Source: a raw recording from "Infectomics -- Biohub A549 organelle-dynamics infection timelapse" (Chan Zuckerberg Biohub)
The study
Live human A549 lung adenocarcinoma cells carrying a fluorescent reporter are imaged over time on Mantis, a combined label-free and light-sheet microscope, either uninfected or infected with Zika or dengue virus (MOI 5), to follow cell organisation during infection.

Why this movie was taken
It is one of 12 uninfected control fields (wells B1 and B4; this is B4, with no virus or vehicle added), a baseline for the infected wells. Top: fluorescence, green = G3BP1 (cytosolic; gathers in stress granules), magenta = mCherry viral infection sensor. From general knowledge, such sensors are anchored in the endoplasmic reticulum and move into the nucleus when cut by the viral protease. Bottom: label-free phase of the same field, one plane. 44 frames, 27.6 min apart, from about 4 to 23.8 h after the other wells were infected; 0.183 µm per pixel. Fluorescence is a projection that may miss part of the cell depth, shown with gamma 0.7; bright parts can saturate. Bleaching, drift and focus are not corrected. Fields of one well may overlap. The field was not chosen for any event.

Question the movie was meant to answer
Without virus, how do G3BP1 distribution, sensor location and cell shape, movement and number behave over about 20 h?

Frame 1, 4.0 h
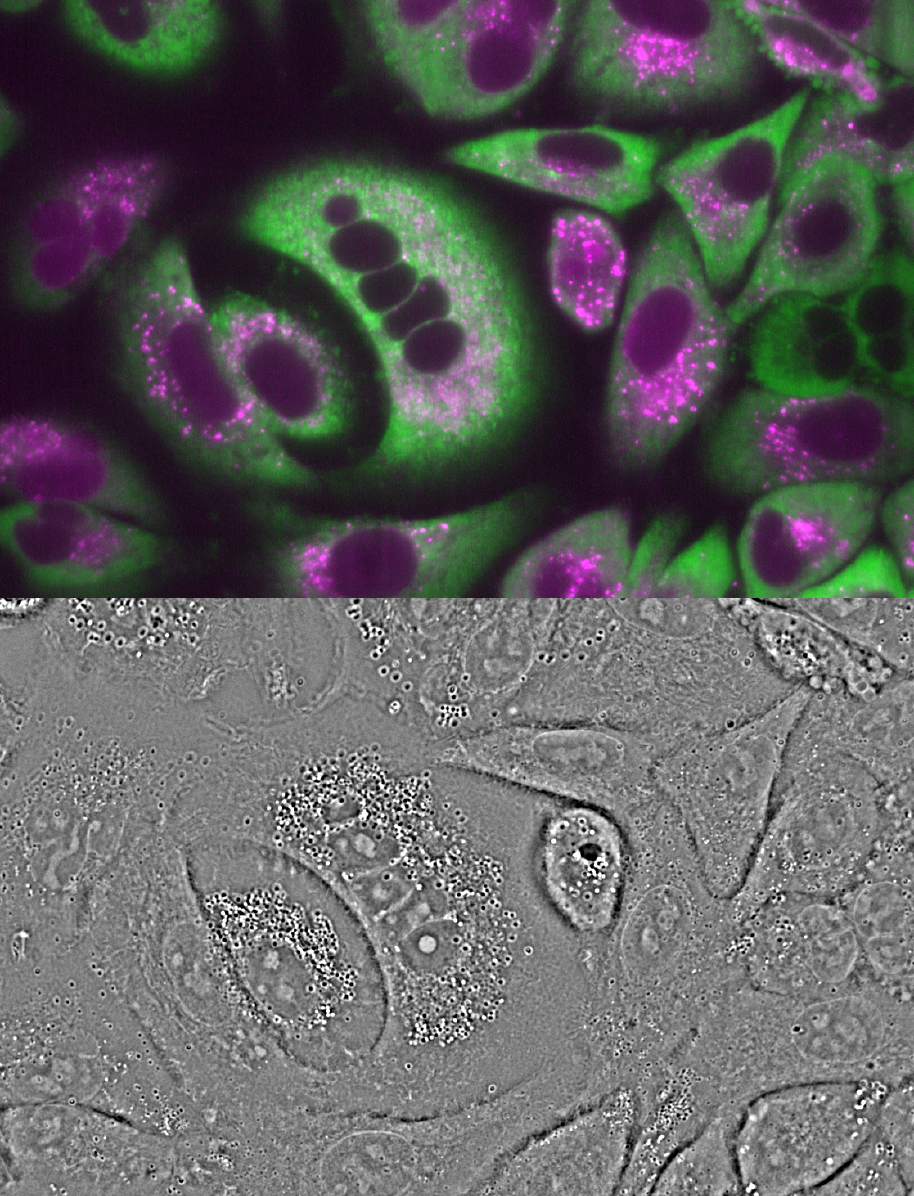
These A549 cells are an adherent lung epithelial line at rest, and the two reporters test whether they stay that way without virus. G3BP1 is an RNA-binding protein that stays dispersed in the cytosol until translation stalls, when it helps condense mRNA into stress granules. The sensor should be held at the ER until a viral protease releases it to the nucleus.

At this point G3BP1 is smooth through the cytoplasm and excluded from nuclei, with no clear stress granules, so translation is probably not broadly arrested. The sensor sits mostly in perinuclear puncta, which may be ER clusters or lysosomes, since mCherry resists acid quenching and can be clipped from fusion proteins there (PMC3931630). Most nuclei also carry a diffuse sensor signal, roughly 0.5 to 0.7 of the perinuclear level; the giant cell's are dimmer but not empty. With no virus added, that is the background any infection readout must exceed.

The population is uneven. One giant cell holds about five nuclear profiles, suggesting failed cytokinesis, fusion or a fragmented nucleus, and curves around a neighbour. Both are packed with refractile granules in phase, probably lipid droplets or, given the line's alveolar type II character (PMC5085087), lamellar bodies. Beside the giant cell, a small, compact cell with little G3BP1, coarse sensor puncta and a dark inclusion looks stressed, perhaps dying. A granular cell at the upper right is fringed by G3BP1-filled knobs that match blebs in phase, not stress granules.

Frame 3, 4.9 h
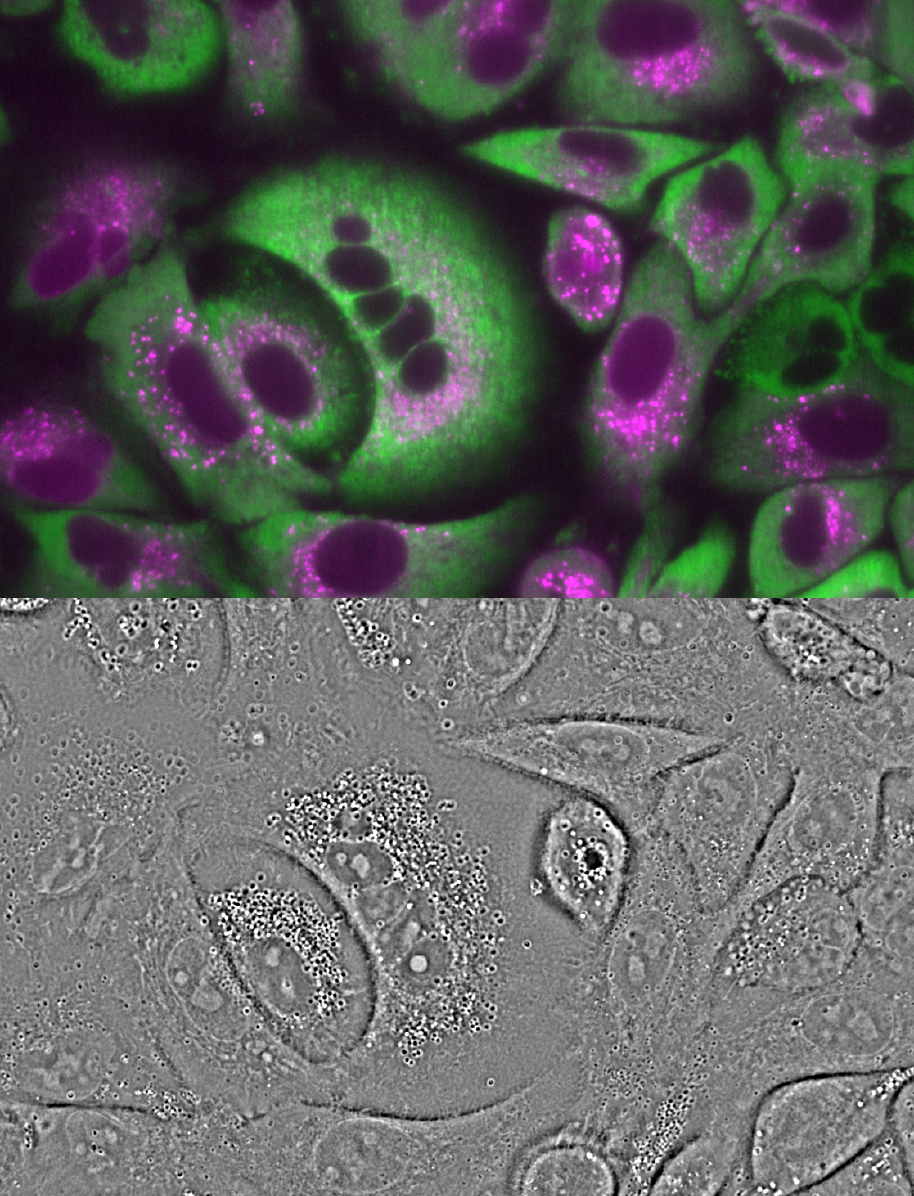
The monolayer is still remodelling, and one cell at the lower edge has probably begun to enter mitosis. It was spread and wedge-shaped through 4.5 h, then became a smooth sphere by 4.9 h with its sensor puncta gathered inside. Rounding within one 28-min interval fits cortical actomyosin tension and loosened adhesion, but condensed chromosomes are not visible, so detachment or early death remains possible.

Interphase cells are motile: the triangular cell pulls in its pointed upper end, the spindle cell extends toward it, and the cell beside the giant pair broadens its G3BP1-filled cytoplasm. The giant cell keeps its chain of nuclei and, like its oval neighbour, its granules.

The compact stressed cell persists without lysing. Its sensor puncta look fewer and larger, perhaps merging lysosomes. A low-G3BP1 cell shows small peripheral G3BP1 dots, too few to call stress granules; elsewhere G3BP1 remains diffuse. Nuclear sensor shows no clear rise, consistent with no viral protease activity.

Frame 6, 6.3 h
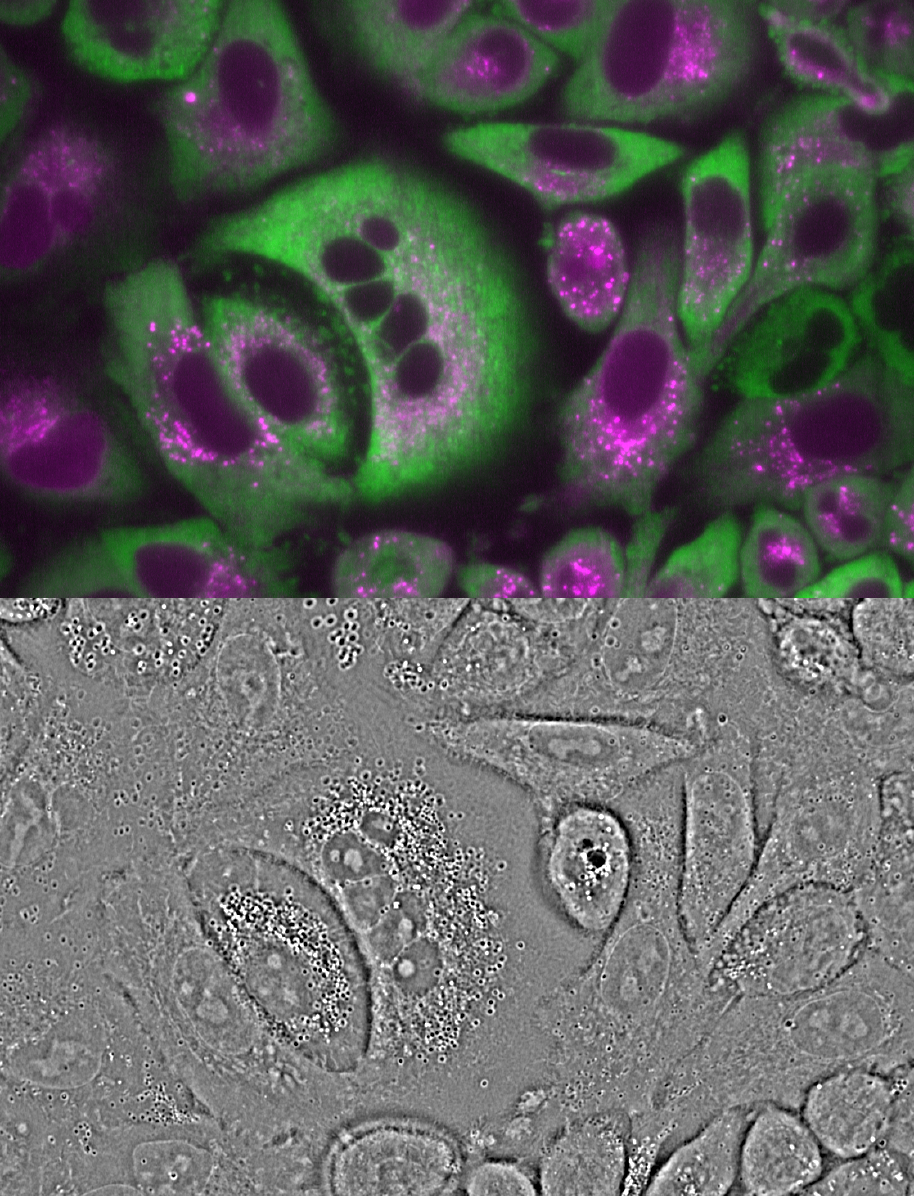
Proliferation now dominates: this uninfected population is cycling, and translation-competent enough to sustain division. The sphere at the lower edge has become two adjoining cells by 5.4 h, so its rounding was mitotic, not death. A lower-right cell, still spread at 5.4 h, rounds by 5.8 h and is two daughters by 6.3 h, each inheriting sensor puncta. A cell at the upper edge probably does the same.

The large-nucleus cell below the giant cell has rounded since 5.8 h. G3BP1 now enters its centre and the nuclear outline is lost, fitting nuclear envelope breakdown, while sensor puncta lie mainly at its periphery. Such openings could let any free mCherry reach the nucleus without protease.

The triangular neighbour narrows, then rewidens, as motile cells do. The giant cell stays undivided. The compact cell's puncta are now finer and more numerous, weakening the earlier merging-lysosome idea. Peripheral G3BP1 dots in the oval cell are ambiguous; elsewhere G3BP1 stays diffuse.

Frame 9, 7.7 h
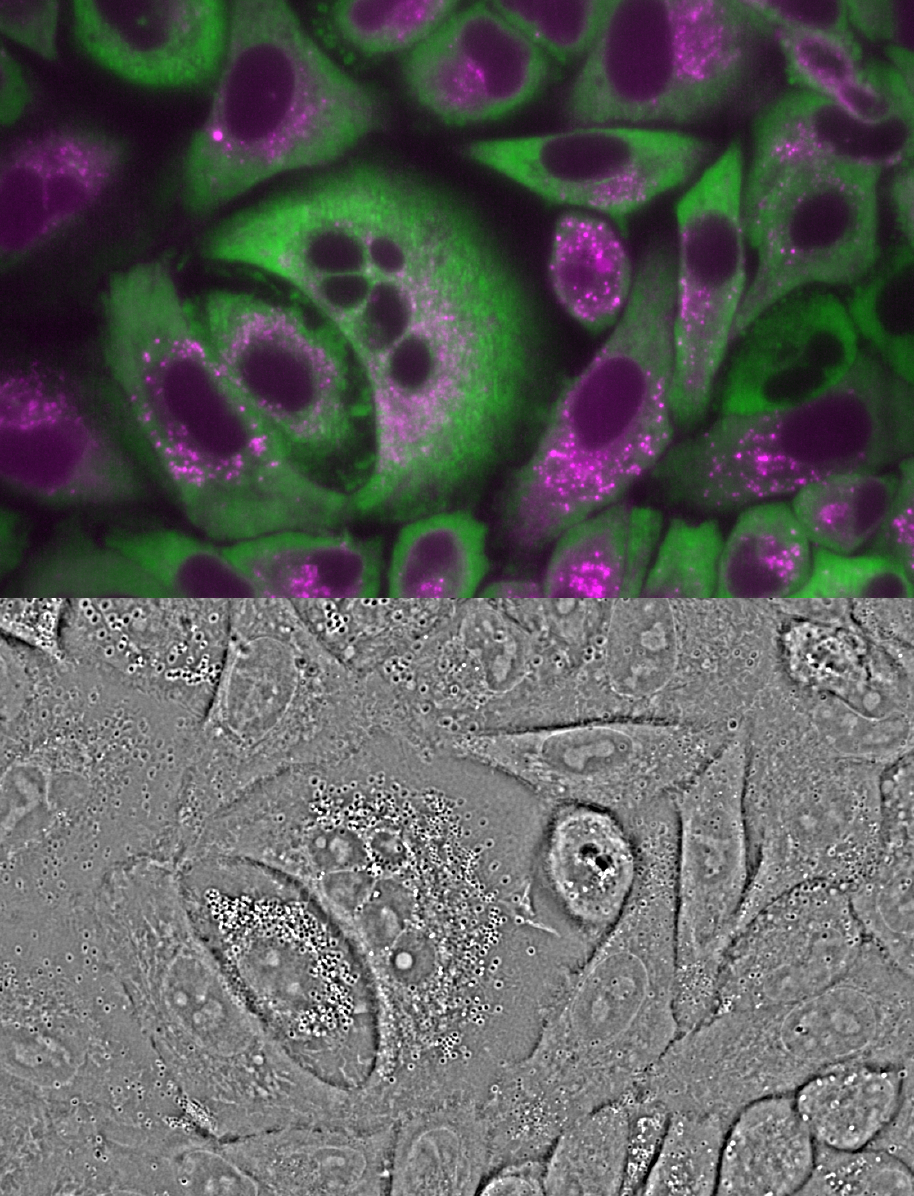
The large-nucleus cell below the giant cell has completed mitosis, confirming the nuclear envelope breakdown inferred at 6.3 h. By 6.8 h two daughters occupy its place, each with sensor puncta and a G3BP1-free nucleus, so envelopes re-formed within one interval. They spread by 7.7 h, probably as focal adhesions and actin networks rebuild, whereas the lower-right daughters remain compact. The right daughter's nucleus carries diffuse sensor, but so did its mother's before division, so this need not be new import of free mCherry.

The cell beneath the compact cell is polarising: its lower end advances steadily, its nucleus moves about 8 µm the same way from 5.8 h and tilts slightly, and sensor puncta spread into the extended cytoplasm. The once-triangular cell lengthens and narrows alongside.

The giant cell's nuclei shift from a chain toward a cluster without dividing, perhaps pulled by microtubule motors or actomyosin. Its G3BP1 is finely mottled, but without discrete stress granules. The compact cell remains intact, although its dark inclusion now looks divided.

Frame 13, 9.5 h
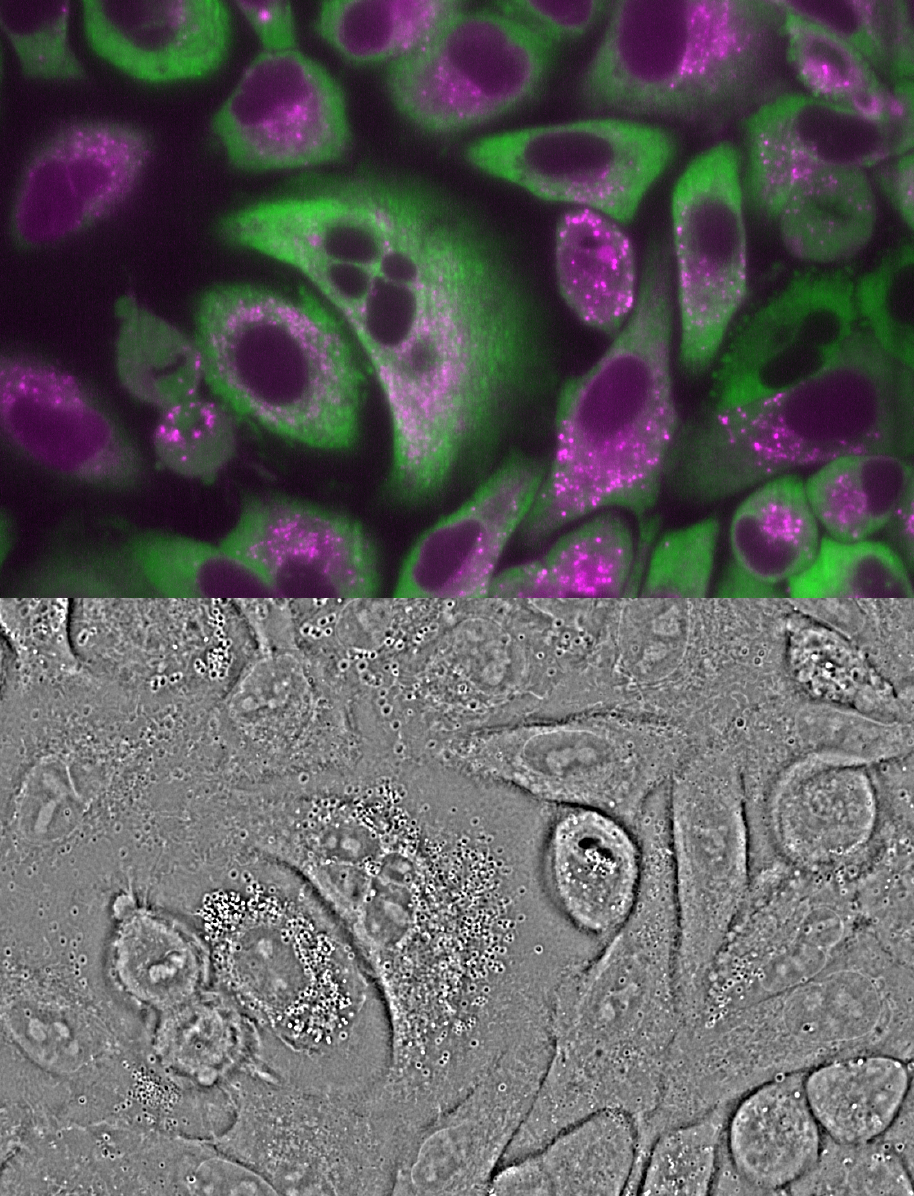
Mitosis continues, and the cell flanking the granule-rich oval cell shows its order clearly. Its nucleus excludes G3BP1 until 8.6 h. By 9.1 h G3BP1 fills the centre as the nuclear envelope breaks down and the cell narrows, and by 9.5 h two blebbing daughters are present. The G3BP1-free bar in the upper daughter is probably condensed chromatin, fitting telophase. Most sensor puncta go to the lower daughter; they were already more abundant on that side, so inheritance is probably stochastic.

The cell above the giant cell rounds at 8.6 h and divides by 9.1 h. The lower daughter soon respreads, with diffuse sensor again in its G3BP1-free nucleus. Near the right edge, another cell rounds by 9.5 h and loses clear nuclear exclusion, probably entering mitosis.

The giant cell's lowest nuclear profile blurs and fills with G3BP1 signal while its neighbours stay sharp. It may be rupturing locally or moving beneath cytoplasm. Its oval neighbour contracts as the gap between them opens. No clear stress granules form.

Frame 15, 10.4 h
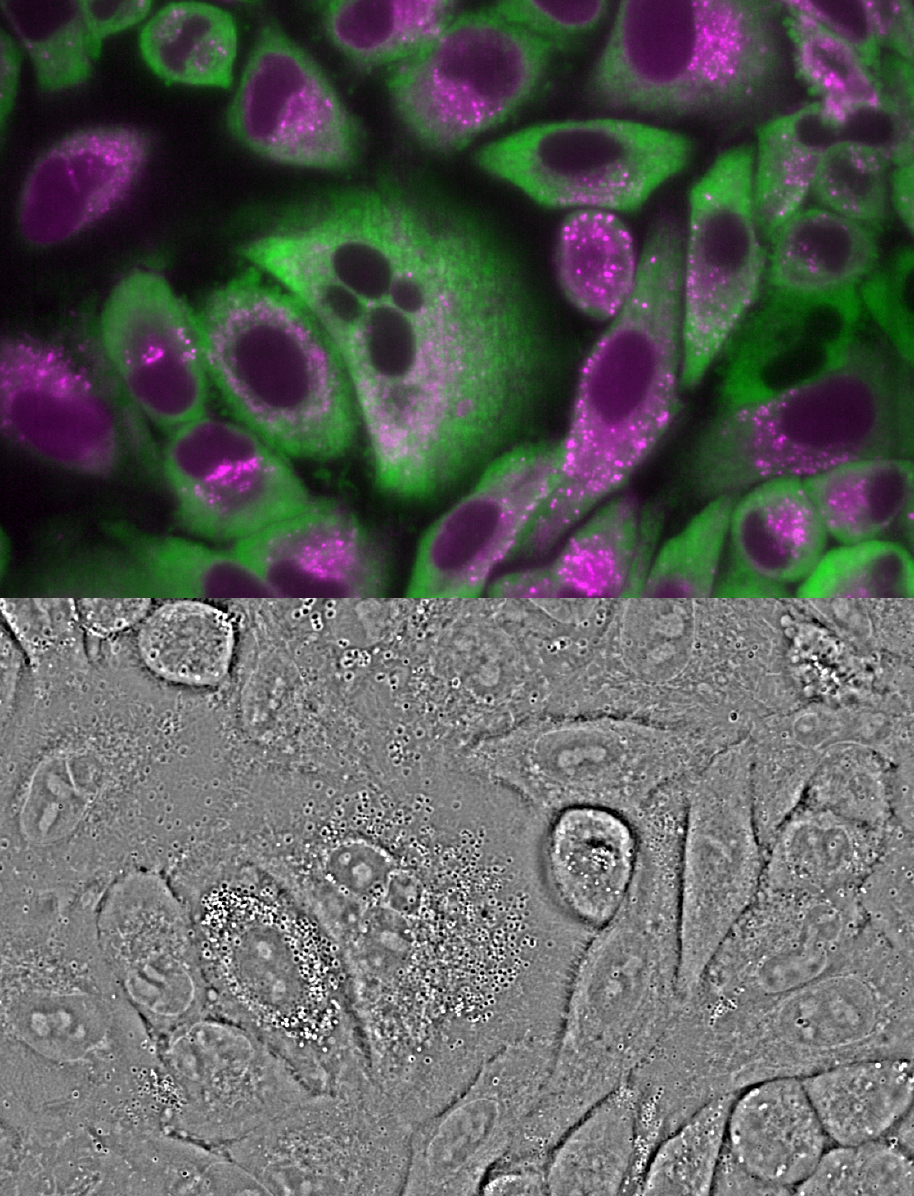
The population is leaving mitosis and re-forming its contacts. The blebbing daughters beside the oval cell have already respread by 10.0 h, presumably as cortical contractility relaxes and adhesions rebuild. Their new nuclei exclude G3BP1 and carry diffuse sensor, again without virus. Their mother's nucleus already held it at 8.1 h, and theirs is only about 1.5-fold higher, so division may add some free mCherry to nuclei but is not needed to explain the signal. Sensor puncta gather tightly beside each nucleus, as lysosomes or Golgi-linked membranes might around the centrosome. The rounded right-edge cell has divided by 10.0 h, confirming its mitosis; the upper-left cell rounds then and has probably divided by 10.4 h.

The oval cell pushes lumpy, G3BP1-containing protrusions into the gap at 10.0 h, and by 10.4 h it and the giant cell have closed most of it, reversing the earlier retraction. Its ambiguous peripheral G3BP1 dots are therefore more likely ruffles or blebs carrying cytosol than stress granules. The giant cell keeps four sharp nuclear profiles, while the fifth stays blurred, leaving rupture unproven.

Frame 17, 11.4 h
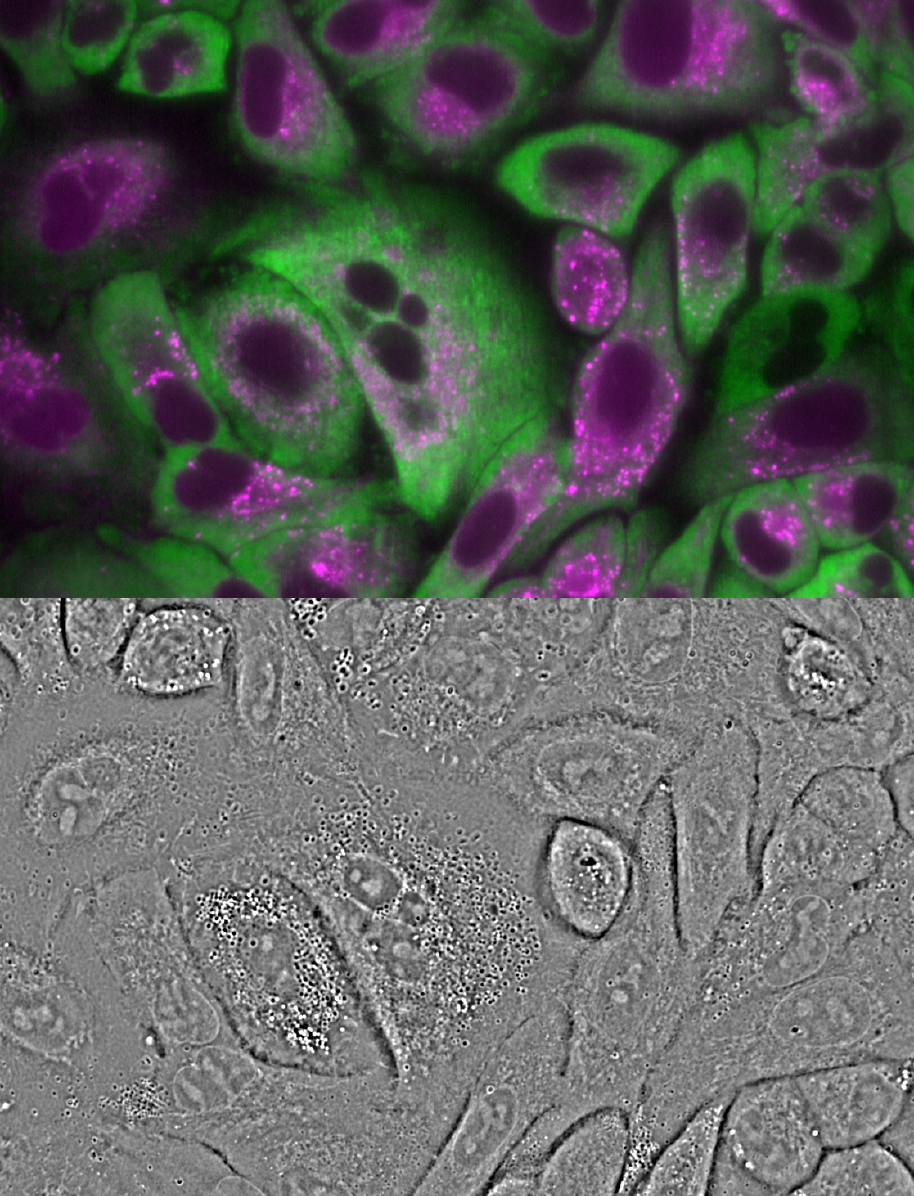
With no new division evident, the cells mainly move and change shape. The giant cell drives its lower end forward to meet the spindle-shaped cell below, while the oval cell broadens along its flank. Its granules spread with its cytoplasm, as expected if adhesion and actin growth flatten the cell. Above the compact cell, a neighbour lengthens at 10.9 h, then retracts both pointed ends by 11.4 h. Its nucleus still excludes G3BP1, so this may be motility or early rounding.

The daughters beside the oval cell keep spreading. The lower one elongates, and its tight sensor cluster disperses into that extension, probably along microtubules.

The giant cell's small left nuclear profile fades as G3BP1 signal covers it, leaving three sharp. Movement beneath cytoplasm now seems likelier than repeated rupture, but focus could contribute.

The compact cell's inclusion condenses to one round body at 10.9 h, matching a hole in both reporters, so it may be a vacuole or dense debris. Stress granules remain absent.

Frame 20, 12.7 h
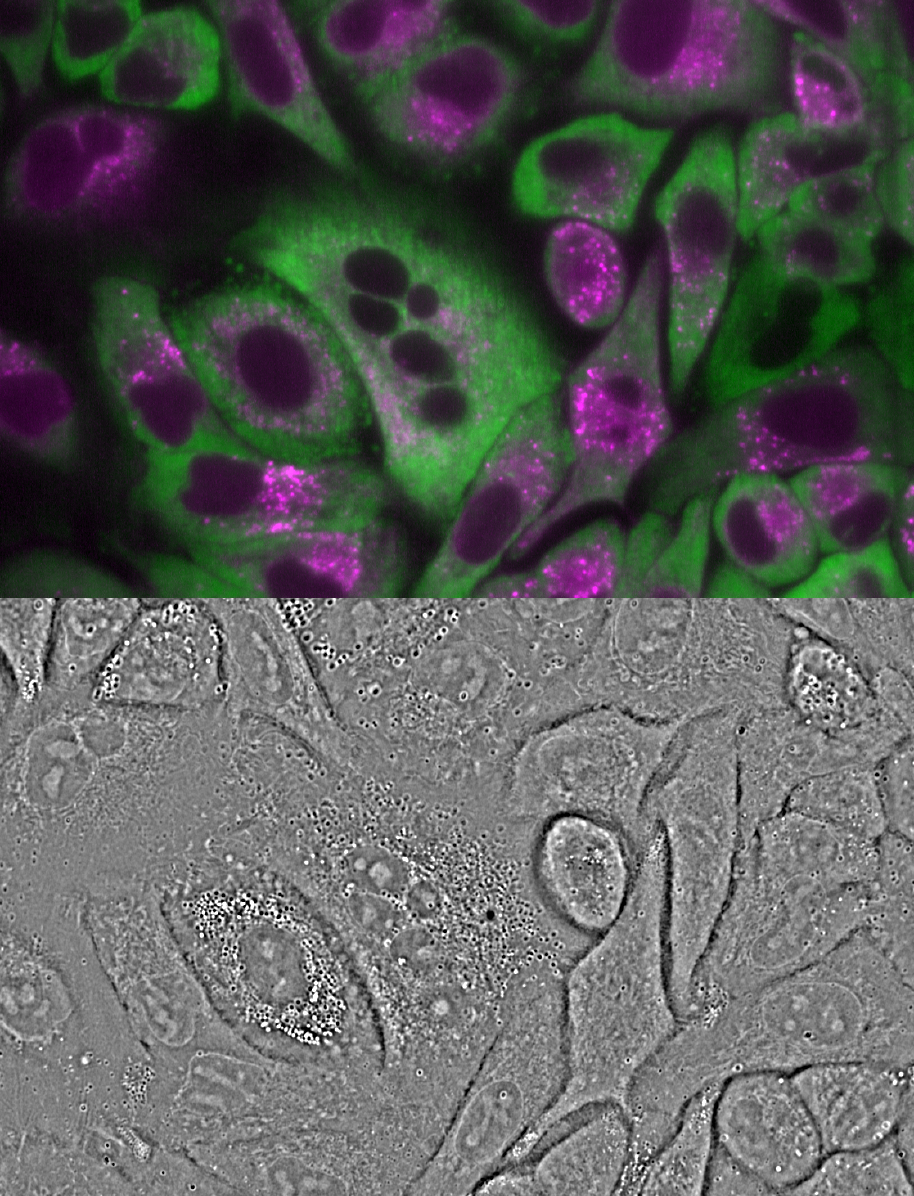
The giant cell keeps its multiple nuclei intact: the left profile sharpens by 11.8 h and the lowest by 12.7 h, so all five again exclude G3BP1. This weakens nuclear rupture and favours nuclei shifting within thick cytoplasm, or focus. Its pointed lower end broadens into a blunt front.

The oval neighbour retracts again. Its granules draw in around the nucleus as G3BP1 dots appear along the thinning margin, most clearly from 11.8 h. Their location fits blebs or retraction remnants better than stress granules, and the interior G3BP1 stays dispersed.

The elongated cell beneath the compact cell changes abruptly. Its large, sensor-filled nucleus is intact at 12.3 h, but by 12.7 h sensor puncta and cytoplasmic signal invade that area and nucleoli vanish from phase. Nuclear envelope breakdown at mitotic entry is likely, though it has barely rounded, so a shift in nuclear depth remains possible.

Above the compact cell, the neighbour re-extends, then blunts without losing its nucleus, supporting motility over mitotic rounding.

